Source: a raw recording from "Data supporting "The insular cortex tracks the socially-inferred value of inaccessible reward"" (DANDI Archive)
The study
Male mice learned that a cue predicts a chocolate milkshake reward. On separate days they got the cue with the reward out of reach while three, one or no other mice could get it. The authors ask how the insula represents a reward only others can reach, and whether such exclusion changes responses to physical pain.

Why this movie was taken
It is one of many recordings made to compare these conditions; this is a one-mouse exclusion session. The awake wild-type C57BL/6J male (Cage20-M2, intermediate rank) carried a one-photon miniscope imaging anterior insular cortex through a GRIN lens. GCaMP7f brightens when neurons are active. Left: fluorescence, fixed contrast. Right: dF/F of the same field against each pixel's 25th percentile in the clip, -1.6% (black) to +23.8% (white). The clip covers 59.7 s, from 31.2 min into a 55 min recording: 200 frames, about 0.3 s apart, each averaging 3 raw frames. It was not chosen for its content; cue times and scale are not given. The stored movie is motion-corrected and apparently spatially filtered, so dF/F is relative and dark halos may be artefacts. Bleaching is uncorrected.

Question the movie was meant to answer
Does activity in anterior insular neurons change during this session, and if so where, when and how synchronously?

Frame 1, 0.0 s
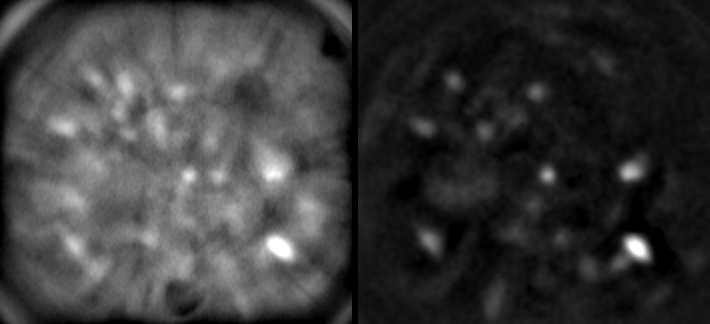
Anterior insular cortex combines taste and visceral signals with input from amygdala, thalamus and frontal cortex, and its mostly excitatory pyramidal neurons, held in check by local interneurons, are thought to signal how much an event matters to the animal. In this mouse those neurons carry GCaMP7f: spikes open voltage-gated calcium channels, calcium binds the sensor, and the soma brightens quickly, then fades more slowly as calcium is pumped out. The sensor's own half-decay is about 0.3 s in fly visual neurons [PMC10060165], but calcium left by a strong burst probably lingers for seconds. A single bright frame therefore reports firing over the preceding moments, probably a burst, rather than individual spikes. The session probes whether this network responds when a learned reward cue is followed by milkshake that only another mouse can reach.

At this moment the network is sparsely active. One neuron is at the top of the dF/F range, a neighbour and a small central cell are moderately raised, and a handful of others are weakly so, while most of the field sits near baseline. Several cells that are bright in raw fluorescence barely register in dF/F, so their brightness probably reflects sensor level or steady calcium. Broad, dim patches are probably out-of-focus cells or neuropil. Whether the active cells fired together cannot be told from one frame, nor can any link to a cue.

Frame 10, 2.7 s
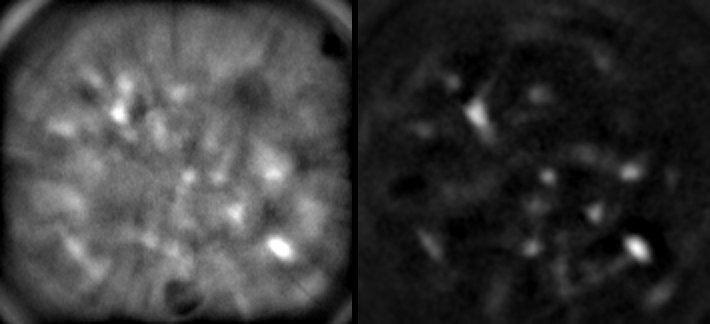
The network stays sparse as individual neurons begin firing at different moments rather than as a whole. A neuron in the upper-left cluster climbs steadily from about 0.3 s to become the second-strongest signal, and a cell between the central and brightest neurons rises by 0.9 s and levels off near 1.8 s. A smaller cell lower in the centre joins only around 2.1–2.4 s. GCaMP7f rises much faster than these one-to-two-second ramps, so calcium is probably building up over repeated spikes rather than a single burst. The upper-left signal is elongated and its lower end was already faintly raised, so it could be a soma with a dendrite or two overlapping cells.

Meanwhile the elongated lower-left neuron and several upper-left cells lose about a third of their signal, consistent with calcium clearance after firing slows. The brightest neuron remains the strongest but has already begun to decline, losing roughly 15% by 2.7 s as its clipped core shrinks, so its firing is probably slackening. The staggered onsets argue against one shared, synchronous drive here.

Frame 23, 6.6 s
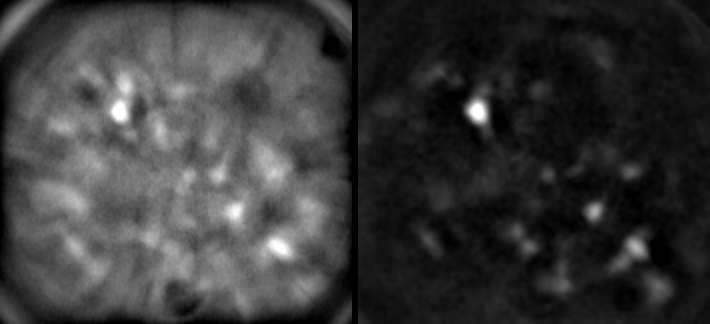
The network's strongest activity moves from the lower-right neuron to the upper-left one, while the population stays sparse. The upper-left neuron reaches the dF/F ceiling by about 3.9 s and holds there through 6.6 s; even slow calcium clearance would have dimmed a silent cell over that time, so it is probably still firing. The lower-right neuron dims gradually, losing only about a third of its signal over four seconds, so its firing probably tapers rather than stops. As it dims, a signal beside it strengthens from about 5 s; these opposite trends favour an overlapping neighbour over its own dendrite.

The cell between the central and lower-right neurons rises again around 5.7–6.0 s, suggesting renewed firing, and a neighbour of the small lower-central cell appears by 5.4 s. The central cell and the diffuse band beside the right-hand neuron fade. These offset changes still argue against common synchronous drive, and activity that moves from cell to cell does not show that these cells excite one another.

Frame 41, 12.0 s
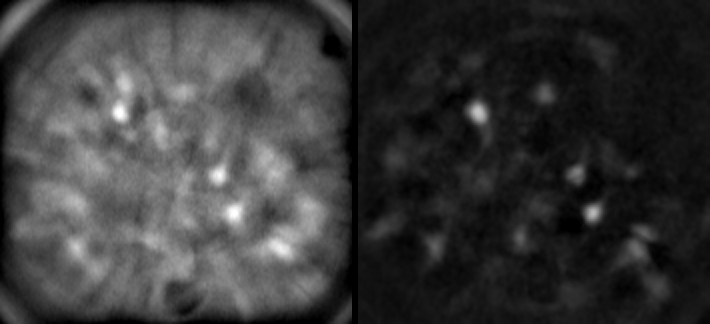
A small group of neurons now becomes active almost together, the first hint of coordination in this clip. A neuron to the right of the small central cell starts to brighten at about 6.9 s and is clear by 7.5 s. By 8.4 s it is joined by a surge in its already active lower neighbour, a weaker rise in an upper-middle cell, and a diffuse patch nearby. The signal beside the lower-right neuron also re-brightens briefly to about 8.7 s. Shared input or local excitation could produce this, but so could chance, and no cue time is available. After peaking, the trio loses about a third of its signal in three seconds. That is far slower than the sensor alone, so firing probably tapers, although slow calcium clearance in the somata could contribute.

The two neighbours each light up a thin process, and the two run parallel, as expected of pyramidal apical dendrites; calcium is probably entering these dendrites as the cells fire. The upper-left neuron also shows a fine tail, favouring the soma-with-dendrite reading, while its signal declines gradually from the ceiling. The lower-right neuron's decline merely pauses, and a separate signal above it becomes distinct by 10.2 s. Lower-left and lower-central signals emerge only from about 11.4 s, so most of the network still does not rise together.

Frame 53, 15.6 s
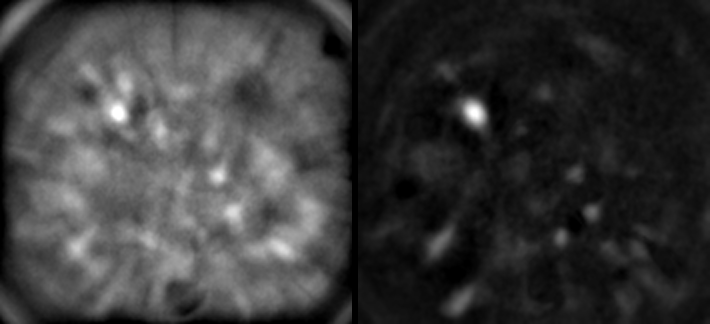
The network's activity shifts again while staying sparse. The trio that brightened together keeps losing calcium, whereas the upper-left neuron reverses its decline after about 12.6 s and climbs to near the ceiling by 15.6 s. That three-second ramp probably reflects renewed, repeated firing. Its fine tail fades as its soma brightens, which weakens my soma-with-dendrite reading; an overlapping second cell is more likely, although filtering could hide a dim process.

Other cells join at different times. A small cell below the fading pair and an elongated lower-edge cell, faintly raised earlier, become clear by 14.4 s. The lower-left neuron dims until about 14.7 s, then surges by 15.3 s, fast enough for a fresh burst. Faint streaks from these last two cells could be dendrites, but off-axis lens distortion can also stretch cells radially. The staggered onsets again argue against one common drive, and the transient dark patches are no evidence of inhibition.

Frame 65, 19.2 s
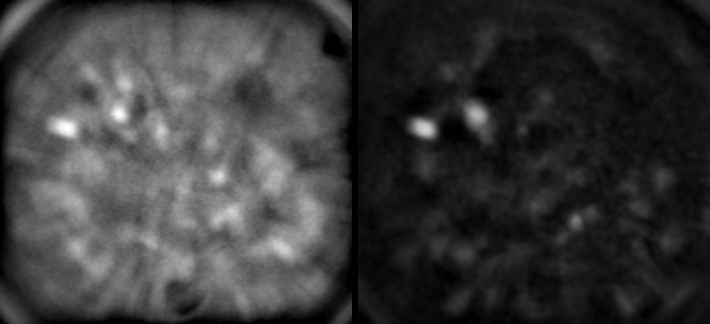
A neuron beside the strong upper-left cell, quiet for the past ten seconds, joins in, and activity shifts again between individual cells rather than rising across the network. Its soma is faintly raised from 15.9 s, climbs for about two and a half seconds, matches its neighbour by 18.0 s and levels off by 18.6 s. This is much slower than GCaMP7f's rise, so calcium is probably accumulating over repeated spikes. The upper-left neuron meanwhile declines gradually from near the ceiling, as if its firing tapers. Inhibition between them is possible, but opposite trends in two cells cannot show it, and the dark zone between them may be a filtering artefact.

The upper-left cell's lower tail returns within one frame at 19.2 s, together with a small tissue shift, so that jump does not settle whether the tail is a dendrite or a second cell. The lower-left neuron fades by half in a little over two seconds, consistent with calcium clearance after its brief surge. A small cell between the two fading lower-central cells emerges from about 17.4 s, where a dark patch had been.

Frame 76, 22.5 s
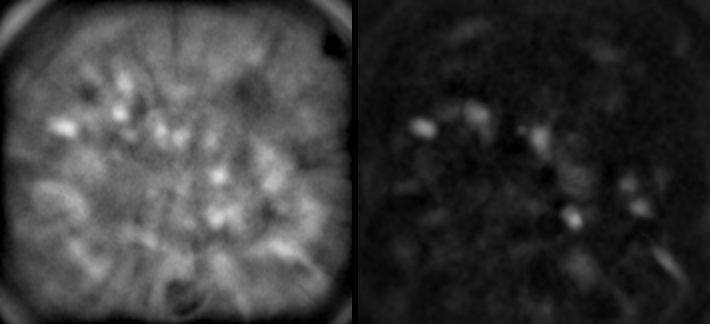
Anterior insula now recruits several separated neurons within about a second, the second and broader hint of coordination in this clip. The small lower-central cell that appeared near 18 s strengthens by 21.9 s as an elongated lower-right signal sharpens from a faint streak. By 22.5 s an upper-middle cell has risen from near baseline and two cells toward the right have brightened. These quick rises suggest fresh firing, probably bursts. The tissue does not move measurably as they rise, so a shift is an unlikely cause. Input shared by part of the network could explain them, but so could chance. A diffuse patch near the centre precedes them from about 20.4 s and may be neuropil or out-of-focus cells receiving input.

The upper-left pair does not join. Both cells dim together over three seconds, losing about 40%, so their firing probably tapers, although slow calcium clearance could also shape this fall. This shared decline weakens the opposite trends I noted earlier as a sign of mutual inhibition. No cue time is available to link to the group's onset.

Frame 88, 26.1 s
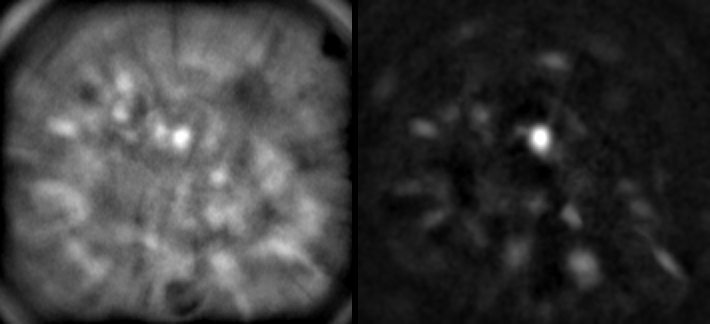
One neuron now dominates the network: the upper-middle cell that joined the group at 22.5 s climbs to the dF/F ceiling by about 24.3 s and stays there through 26.1 s, brightening clearly in raw fluorescence too. A rise over nearly two seconds, then a plateau, suggests sustained repeated firing, though clipping hides any further change. From 23.1 s a thin process leads away from its soma and stays lit as it fires, probably a dendrite admitting calcium.

Its companions diverge. The two cells toward the right fade, and the small lower-central cell dims, so any input shared at 22.5 s did not keep the group active together. Elsewhere, two elongated lower-left cells brighten together by 23.1 s and fade over the next three seconds, a lower-central cell builds until about 24.9 s, and two more appear late, one near the top from 24.9 s and one low in the field at 26.1 s. The upper-left pair keeps declining. Recruitment remains mostly staggered and sparse.

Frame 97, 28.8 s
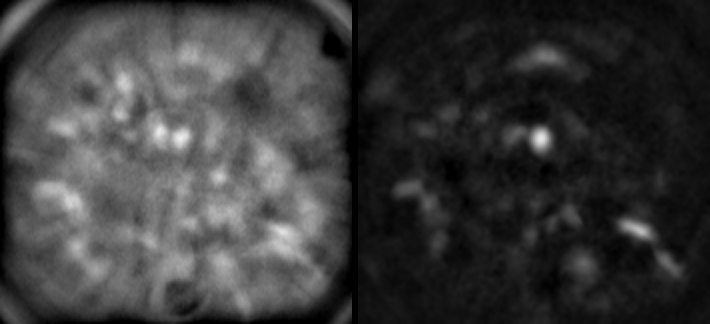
Anterior insula recruits another scattered group within about a second while its dominant neuron winds down. By 27.0 s the dominant cell's immediate neighbour brightens, the signal near the top broadens into an arc, and an elongated cell toward the lower right, last active near 10 s, begins a climb that levels off around 28–28.5 s. A lower-left cell and a small lower-central one, with a faint process, follow by 27.6 s. This is the third hint of partial coordination, and shared input could explain it, as could chance. The tissue is at its steadiest during these rises, so movement is not a likely cause, although lens distortion probably shapes the arc.

The upper-middle neuron slips below the dF/F ceiling but stays bright, losing only a fifth in nearly three seconds, so its firing probably tapers; its thin process fades too. The lower-right cell lies end to end with the edge streak that was already lit. Its earlier episode near 10 s came without the streak, so these are probably two cells. The group soon diverges: the lower-left elongated cells build through about 28.5 s while the small lower-central cell fades.

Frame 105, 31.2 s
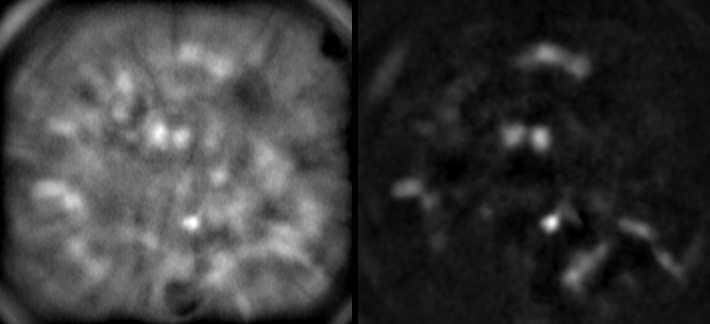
Anterior insula recruits a fourth scattered group within about a second as its earlier leaders quieten. The dominant cell's immediate neighbour surges by 29.7 s, roughly matching it, then eases slightly, as expected if a burst gives way to weaker firing. A small lower-central neuron emerges by the same time and climbs to near the dF/F ceiling by 31.2 s, so calcium is probably accumulating over repeated spikes. The faint wedge beside this cell barely changes as its soma brightens severalfold, so it is more likely another cell or neuropil than its dendrite.

Low in the field, a diffuse patch becomes an elongated signal from 30.0 s, perhaps a second cell or process overlapping the first. The arc near the top gains a distinct second end, suggesting at least two cells. Partly shared input could explain these onsets, but faint edge streaks appearing around 30 s leave a tissue or focus shift possible. The lower-right cell fades, while a lower-left cell dips and re-brightens only by 30.9 s, so the network still does not act as one.

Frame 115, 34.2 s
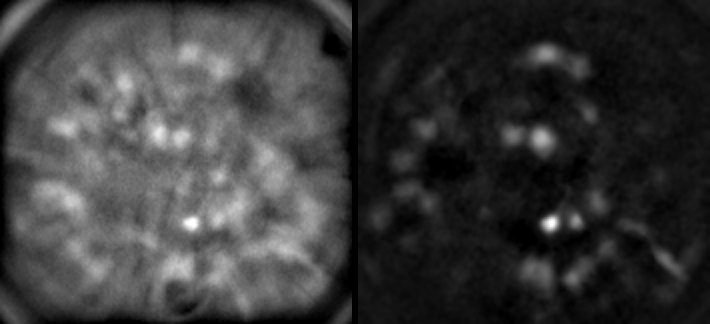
Anterior insula keeps adding neurons one after another, while its strongest cell stays active. The small lower-central neuron remains at the dF/F ceiling for three seconds, longer than GCaMP7f would stay bright without further spikes, so it is probably still firing. Beside it, a round soma emerges from the wedge's lower end at 33.3 s and sharpens by 34.2 s, supporting my reading that another cell lies there.

A neuron up and to the right rises from about 31.5 s, peaks around 32.1–32.7 s and fades. The lower-right cell dims to a thin line continuous with the edge streak, which brightens; their opposite trends favour two cells, the line perhaps being the edge cell's process. The low elongated signal separates into two spots as it fades, favouring overlapping cells.

A left-hand neuron joins by 32.1 s. Above it, the upper-left neuron that fired at 16–19 s re-awakens only at 34.2 s. Low in the centre, one signal builds steadily from about 32.4 s and a second appears beside it at 33.9 s. These scattered onsets argue against one common drive.

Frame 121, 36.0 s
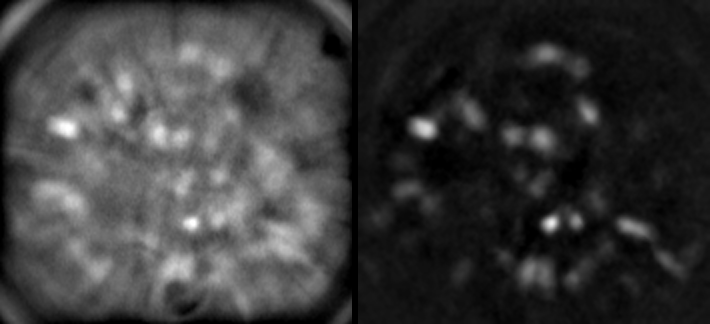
Anterior insula brings in another scattered set of neurons, with overlapping but not identical timing, and its upper-left pair fires again. The upper-left neuron that re-awakened at 34.2 s climbs steadily to near the dF/F ceiling by about 35.7 s, a ramp slow enough to suggest repeated spikes. From about 34.8 s its elongated neighbour follows and is still rising; it overlaps the neuron that was strong from 4 to 18 s and is either that cell or one lying against it. The lower-right cell revives from about 34.5 s, an upper-right cell strengthens from about 34.8 s, and a small central signal emerges only by 36.0 s. Partly shared input could explain the overlap. One of the clip's largest tissue shifts, still a fraction of a cell width, falls at 34.5 s and may sharpen the earliest jumps, but the rises continue well past it.

The lower-right cell regains a thick, soma-like body while the edge streak dims, so my suggestion that its thin line was the edge cell's process now looks less likely. The broad low signal separates into two side-by-side spots, probably adjacent cells. Meanwhile the upper-middle pair dims slowly, and the small lower-central neuron slips only slightly, so its firing probably continues.

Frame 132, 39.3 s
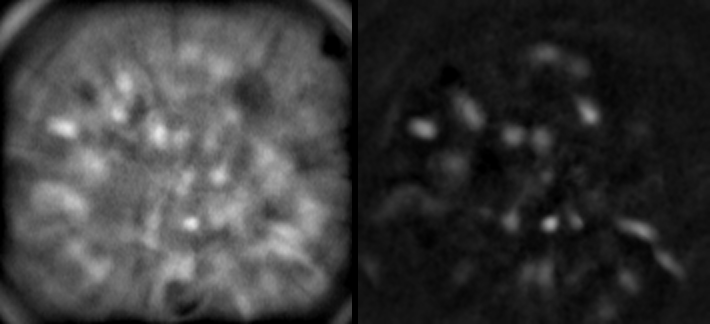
Anterior insula is partly winding down, with calcium falling slowly in several of the cells it had recruited while others still climb. The upper-left neuron, one of the upper-middle pair and the small lower-central neuron each lose about a third of their signal over three seconds, so their firing probably tapers rather than stops. The other upper-middle cell holds steady and ends up the brighter of the two. Field fluorescence does not fall, so bleaching does not explain the decline.

The lower-right cell is the main exception: it climbs to a peak near 37.2 s before easing. The upper-left cell's elongated neighbour also peaks around 37.2 s and then fades. A lower-right-edge cell appears by 36.6 s. In the centre, one small signal is gone within about two seconds, as after a brief burst, while the round neuron beside it, active at the start of the clip, rises from about 35.7 s and stays moderately raised. The edge streak brightens by 38.1 s as the lower-right cell dims, again favouring two cells.

Late on, a diffuse left-hand patch builds from about 37.5 s, the upper-right cell strengthens, and a small cell beside the lower-central neuron appears at 39.0–39.3 s. The tissue barely moves then, so this last rise is probably fresh firing.

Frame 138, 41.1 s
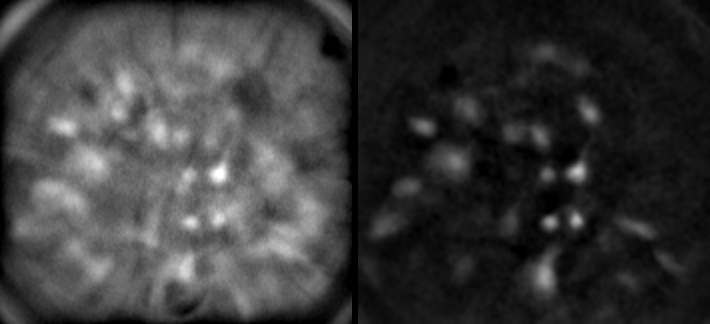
Anterior insula recruits a local central group while its earlier leaders keep winding down. At 39.6 s the larger central neuron switches on, and its smaller companion, already moderately active, steps up with it. The larger one is the neuron that led the trio near 8 s, with the same soma and thin process. The smaller levels off by about 40.2 s, whereas the larger climbs until 41.1 s. The soma just right of the lower-central neuron surges only from about 40.2 s, as the cell that appeared on the other side at 39.3 s fades. These ramps are slow for GCaMP7f, so calcium is probably accumulating over repeated spikes. Shared input or local excitation could explain the overlap. The 39.6 s onset comes without measurable tissue movement, but small shifts at 40.5–41.1 s may add to the later rises.

The larger neuron again lights its thin process, toward the upper-right cell, which is dimming, so the process is probably the active neuron's own dendrite. Low in the field, one of the paired spots strengthens into a soma-like body with a curved, dendrite-like extension. On the left, the diffuse patch keeps building and a faint arc resolves into two separate signals, probably two cells. The lower-right cell and edge streak now fade together, but their separate earlier episodes still favour two cells.

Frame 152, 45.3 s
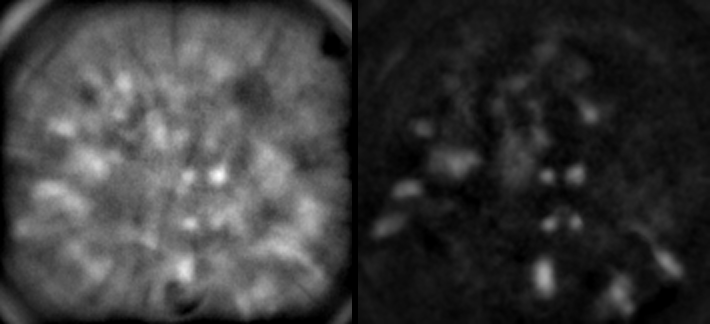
Anterior insula's central group winds down while activity regroups toward the left and lower right, again without network-wide synchrony. The larger central neuron peaks by 41.7 s, then loses nearly half its calcium signal over more than three seconds, so its firing probably tapers. Its thin process fades with it, supporting the dendrite reading. The smaller central neuron instead brightens by about half to a peak near 42.3 s, after its companion has turned down, then sinks back. This offset argues that the two do not simply share one drive. The lower pair dims too.

Low in the field, the soma brightens by 41.7 s and stays active as its curved extension disappears, so that extension now looks more like another cell's process than its own dendrite. The left-hand patch gains a second lobe by 42.6 s, probably an overlapping cell, and starts fading after about 43.5 s. The two elongated lower-left cells dim, then re-brighten together from about 43.8 s, consistent with shared input. A lower-right signal builds from 41.7 s, and the edge streak strengthens as its neighbour thins, again as two separate cells would.

A broad central haze builds from about 43.8 s and is clear by 44.7 s, perhaps neuropil or out-of-focus cells.

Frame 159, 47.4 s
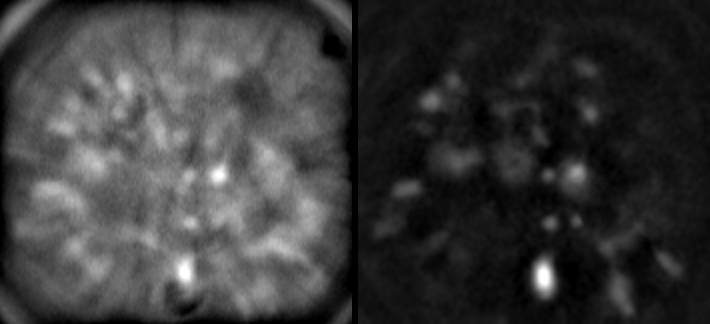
One neuron again dominates anterior insula while most other active cells lose calcium. The low soma climbs from about 45.6 s, reaches the dF/F ceiling by 46.8 s and stays there, brightening clearly in raw fluorescence too. A ramp of about a second followed by a plateau suggests repeated spikes adding calcium faster than it is cleared, though clipping hides any further rise.

The larger central neuron reverses its decline by 46.8 s, but a broad halo appears mainly to one side of its soma, so an overlapping out-of-focus cell or local neuropil may contribute. The central haze now resembles a rounded ring with a dimmer middle, favouring a defocused cell over the diffuse neuropil I suggested.

Two upper-left cells rise in turn, one by 45.9 s and its neighbour through 47.4 s. A lower-right signal emerges at 46.8 s and gains a branch-like extension, while the edge streak and its thin line fade. Of the elongated lower-left pair, one cell re-brightens briefly near 46.5 s while its partner keeps fading, so the pair no longer acts together. The left-hand patch and lower-central pair also dim, so recruitment remains staggered.

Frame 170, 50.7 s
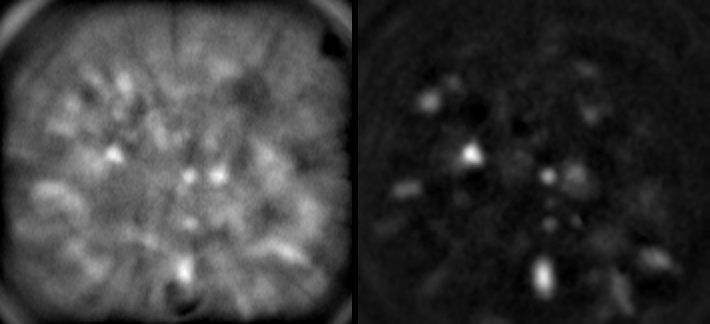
A left-hand neuron takes over as anterior insula's strongest signal while the low soma winds down. A compact soma sharpens from the second lobe of the left-hand patch at 48.6–49.2 s and climbs to about the dF/F ceiling by 50.7 s, brightening clearly in raw fluorescence too. This ramp of about two seconds suggests calcium building up over repeated spikes. The rest of the patch fades, supporting the earlier reading of an overlapping cell. The low soma dims only gradually, so its firing probably tapers.

The smaller central neuron rises from about 49.8 s and outshines its larger neighbour. That neighbour's core fades more than its surrounding halo, favouring a separate out-of-focus cell or neuropil beneath it. The central haze fades as well.

At lower right, a new soma grows from about 48.6 s just inside the edge streak. It lies about a cell's length from the earlier lower-right cell, whose own position sinks to baseline, so this is probably a third neuron there rather than the same one firing again. The branch-like extension disperses. One elongated lower-left cell dims and then recovers by 50.7 s, but its partner stays faint, weakening the case for input shared by that pair.

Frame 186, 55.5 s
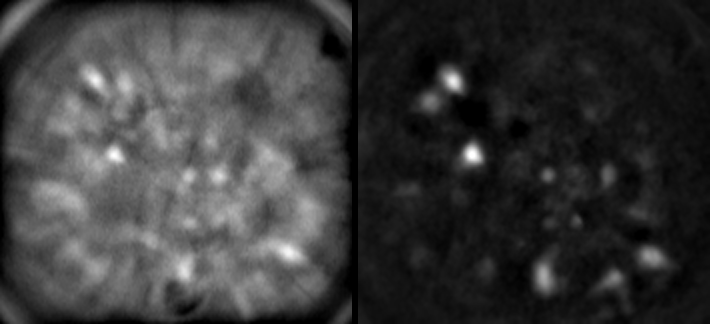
Anterior insula keeps the left-hand neuron firing while adding an upper-left one, so activity is sustained in a few cells rather than shared. The left-hand neuron stays around the dF/F ceiling for nearly five seconds and even regains strength near 54 s, which clearance alone could not do, so it must keep receiving calcium from further spikes. The upper-left cell is faintly raised by 51.6 s and climbs most steeply after 53.4 s to near the ceiling by 55.5 s, brightening clearly in raw fluorescence. That ramp suggests accelerating, repeated firing. Its neighbour does not follow, and the dark zone beside them deepens, probably through filtering or the choice of baseline rather than inhibition.

The new lower-right soma flickers, dims until about 52.8 s, then strengthens again as the signal next to it regains a branched shape. The soma right of the lower-central neuron fires briefly, rising within about half a second to a peak near 52.2 s. The low soma's curved extension returns by 53.4 s while the soma itself dims, again favouring another cell's process. The larger central neuron's core fades to leave a ring, supporting a defocused cell beneath it. The elongated lower-left cell fades after about 52 s, and a small cell on the right emerges only from 54.9 s, so onsets remain staggered.

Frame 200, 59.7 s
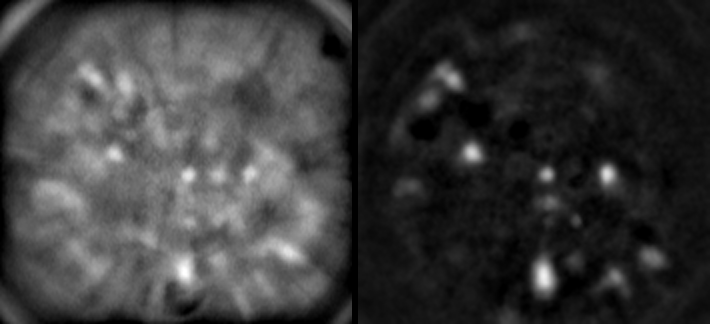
Anterior insula ends the clip by shifting activity from its left side toward the right and low in the field. The right-hand cell that emerged near 55 s climbs to the dF/F ceiling by 58.2 s, brightening in raw fluorescence too, then eases by 59.7 s. This ramp suggests repeated spikes, followed by slower firing. The smaller central neuron and low soma strengthen only after about 57 s; their overlapping rises could reflect shared input, but the central neuron peaks near 58.8 s while the low soma levels off only near 59.4 s. The low soma's curved extension vanishes as it brightens, again favouring another cell's process.

The left-hand and upper-left neurons dim over several seconds, so their firing probably tapers. A second lobe grows beside the upper-left cell from about 56 s, and an arc appears with faint rings at the field edge; small tissue shifts at 58.5 and 59.1 s probably contribute to the arc and rings.

Across this minute, activity clearly changes, but through sparse, mostly staggered recruitment. The brief overlaps involve no more cells than independent timing would produce, although a group of about five could pass unnoticed. Without cue times, none of it can be tied to exclusion.

